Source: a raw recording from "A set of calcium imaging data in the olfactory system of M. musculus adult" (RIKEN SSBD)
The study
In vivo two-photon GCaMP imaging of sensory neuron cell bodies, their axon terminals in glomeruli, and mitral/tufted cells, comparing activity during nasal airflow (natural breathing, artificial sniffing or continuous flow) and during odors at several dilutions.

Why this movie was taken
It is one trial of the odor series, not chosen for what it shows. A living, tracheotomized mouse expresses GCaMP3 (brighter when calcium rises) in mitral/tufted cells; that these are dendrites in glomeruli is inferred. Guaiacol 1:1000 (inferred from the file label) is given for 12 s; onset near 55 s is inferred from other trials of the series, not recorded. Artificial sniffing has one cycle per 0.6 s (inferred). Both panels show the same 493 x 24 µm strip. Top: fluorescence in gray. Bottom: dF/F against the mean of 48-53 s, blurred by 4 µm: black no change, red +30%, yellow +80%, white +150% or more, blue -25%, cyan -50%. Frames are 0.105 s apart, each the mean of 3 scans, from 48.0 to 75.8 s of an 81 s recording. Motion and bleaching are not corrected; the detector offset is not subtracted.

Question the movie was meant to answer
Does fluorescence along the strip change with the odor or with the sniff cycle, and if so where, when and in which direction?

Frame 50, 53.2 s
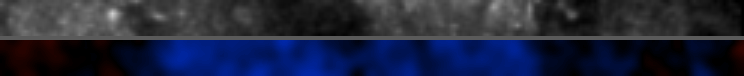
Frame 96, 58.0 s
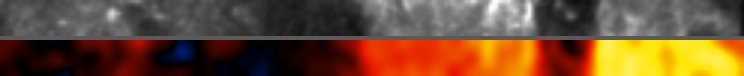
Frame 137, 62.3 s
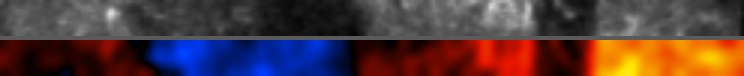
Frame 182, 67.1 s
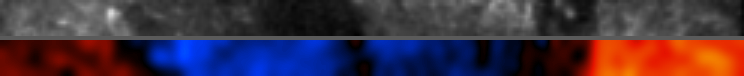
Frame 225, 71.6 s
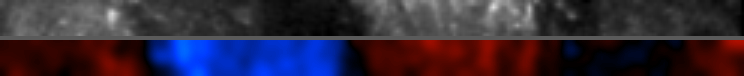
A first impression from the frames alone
Tufts excited within one sniff of odor, then silenced for about 15 s, outlasting the odor by 5-6 s. The domain jumps at about 55.1 s and peaks near 74%. It is back at baseline by about 57.6 s and then sits 15-20% below with almost no airflow peak until about 72.5 s, while the neighbour and flank keep cycling. Losing the airflow-driven peaks as well as the odor drive means the tufts no longer follow an input they followed before. Possible causes are depolarization block or adaptation of strongly driven sensory neurons, slow presynaptic or tuft inhibition, and lingering odor. Peaks return sniff by sniff from 72.5 s, each larger than the last, while troughs stay low. This fits input recovering in phasic form, but the calcium signal alone cannot identify the cause. The notes report the same biphasic course in three other guaiacol trials of this field.

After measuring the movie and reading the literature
Odor burst silences a glomerulus beyond the odor
In four of four trials in one mouse, a strong smell made one cluster of output-neuron dendrites in the olfactory bulb fire up for about two and a half to four seconds and then lose its normal response to every sniff until about four to seven seconds after the smell ended; the cause was not tested.

What could not be tested comes first: nothing here images sensory terminals or glutamate, no dilution, blank or other-odor movie was offered, and all four trials share one field of one mouse. The cause is therefore inference.

Seen, in 4 of 4 trials: the central tuft domain brightens with each artificial sniff until guaiacol arrives, then jumps (+0.75 dF/F in movie 22), declines over several sniffs and settles 0.17-0.20 below baseline. That is below the pre-odor sniff trough (-0.13), so tonic signal is lost as well as peaks. The dome, taken as odor marker, halves at 67.7 s; at 68-71 s the tuft keeps 2% of its sniff rhythm, a quarter returns at 72.7 s and half at 74.0 s. Neighbour and flank cycle throughout, so ventilation and imaging continue. The first reader was right, except that excitation lasts 2.5-4.2 s.

In file order (time order inferred), excitation shrinks (0.94, 0.75, 0.72, 0.68) and quarter recovery moves from 71.4 to 72.7, 73.7 and 74.7 s, while the airflow response before odor does not change.

During odor a small rhythm, 10-25% of normal, remains about half a cycle from the airflow phase (4/4) and vanishes after odor. Mixing in flank, neighbour and dome leaves 81-91% unexplained. Processing is an unlikely source: averaging 3 scans damps a 1.67 Hz rhythm but cannot invert it in one domain.

Best reading, about 0.5: this glomerulus lost its receptor-neuron input through adaptation or spike failure. It fits the tonic loss, the lack of rebound at odor end, and the gradual return of peaks. Published work links mitral/tufted suppression to reduced glutamate (PMC8059884) and post-odor habituation to the periphery.

Measurements against it: the additional drop at odor offset, which I first counted as support, is only the earlier decline continued in movie 22 and is withdrawn. Recovery is latest where the neighbour rebounds most after odor, which would suit inhibition or lingering odor. The silence grows while the odor peak shrinks. Bulbar adaptation with stable sensory calcium has been published. Inhibition stays at about 0.27.

The likely source paper could not be opened; its label suggests that this trial is plotted. Excitation followed by suppression is known. Left as new, within the passages read, is the loss of airflow following for seconds beyond the odor, later in each file. Decisive test: image terminals or glutamate here over dilutions and trial intervals; input loss predicts that they lose their airflow peaks too.

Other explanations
1. Lateral, local or presynaptic inhibition recruited by odor or by the neighbour's post-odor rebound: about 0.27. For: neighbour rebound ranks with recovery delay (n=4). Against: no rebound of the tuft when the dome shuts off; the neighbour's sniff peaks before odor coexist with normal tuft peaks; CGP35348 left mitral/tufted suppression in place in PMC8578712 (speaks only to GABA-B).
2. Odor lingering in mucus and holding receptor neurons in block: about 0.15. For: neighbour and dome outlast odor by seconds, recovery graded. Against: the inverted rhythm ends near the dome's fall.
3. Mitral/tufted intrinsic depolarization block or afterhyperpolarization: about 0.06. Sustained depolarization fits poorly with calcium below baseline; afterhyperpolarization is not excluded.
4. Motion, focus, bleaching, blood flow: about 0.02. Dimming stops at domain borders, recovers, and in-plane shifts are at most 1.8 display px (1.2 um); focus was not measured directly.
5. Inverted rhythm as spill-over: unlikely in simple form (81-91% unexplained); scattered light from tissue outside the strip is not excluded.

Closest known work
Nearest opened: PMC8059884 (passages read): glutamate onto mitral/tufted cells adapts strongly at higher concentration; biphasic excitation-suppression in 3.5% (26/748) of glomerulus-odor pairs; calcium suppression accompanied by glutamate suppression. Same: excitation then suppression. Differs, and what is left as new: loss of the airflow-driven sniff response itself, outlasting a 12 s odor by 4-7 s, later in each successive file, with a weak half-cycle-shifted rhythm during odor.
PMC8578712 (passages): blocking postsynaptic circuits reduces adaptation; suppression persists in CGP35348.
PMC4585128 (passages): 30 s odor reduces later odor responses for about 4 min, attributed to receptor neurons; tests odor, not airflow, responses.
PMC8474650 (passages): mitral/tufted adaptation with stable receptor-neuron calcium; counterevidence.
PMC3027679 (passages): rat mitral/tufted cells paced by airflow.
PMC7335155, PMC13116878, PMC5890244 (passages): no match. PMC11908152: term search, no match. PMC6666444 (Lecoq 2009, 'Peripheral adaptation codes for high odor concentration in glomeruli'): not openable, the strongest unread lead.

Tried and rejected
Extra drop at odor offset: withdrawn, does not survive extrapolation in movie 22. Gray-panel dF/F: overstated by display black level, replaced by colour decoding; the colour lookup anchors were estimated, so absolute dF/F is approximate. Absolute sniff phase: drifts, replaced by phase relative to the flank. Travelling end of the response: zero crossings within the tuft differ by under 1.3 s except the border bin beside the neighbour, no wave claimed. One search refused, none left.
Processing check: each frame averages 3 scans (0.105 s), which damps but cannot remove or invert a 1.67 Hz rhythm in one domain only; the 4 um blur mixes only domain borders; the 48-53 s reference sets the zero but not the loss of rhythm; the excerpt ends at 75.8 s and so cuts off full recovery (50% not reached in 24).

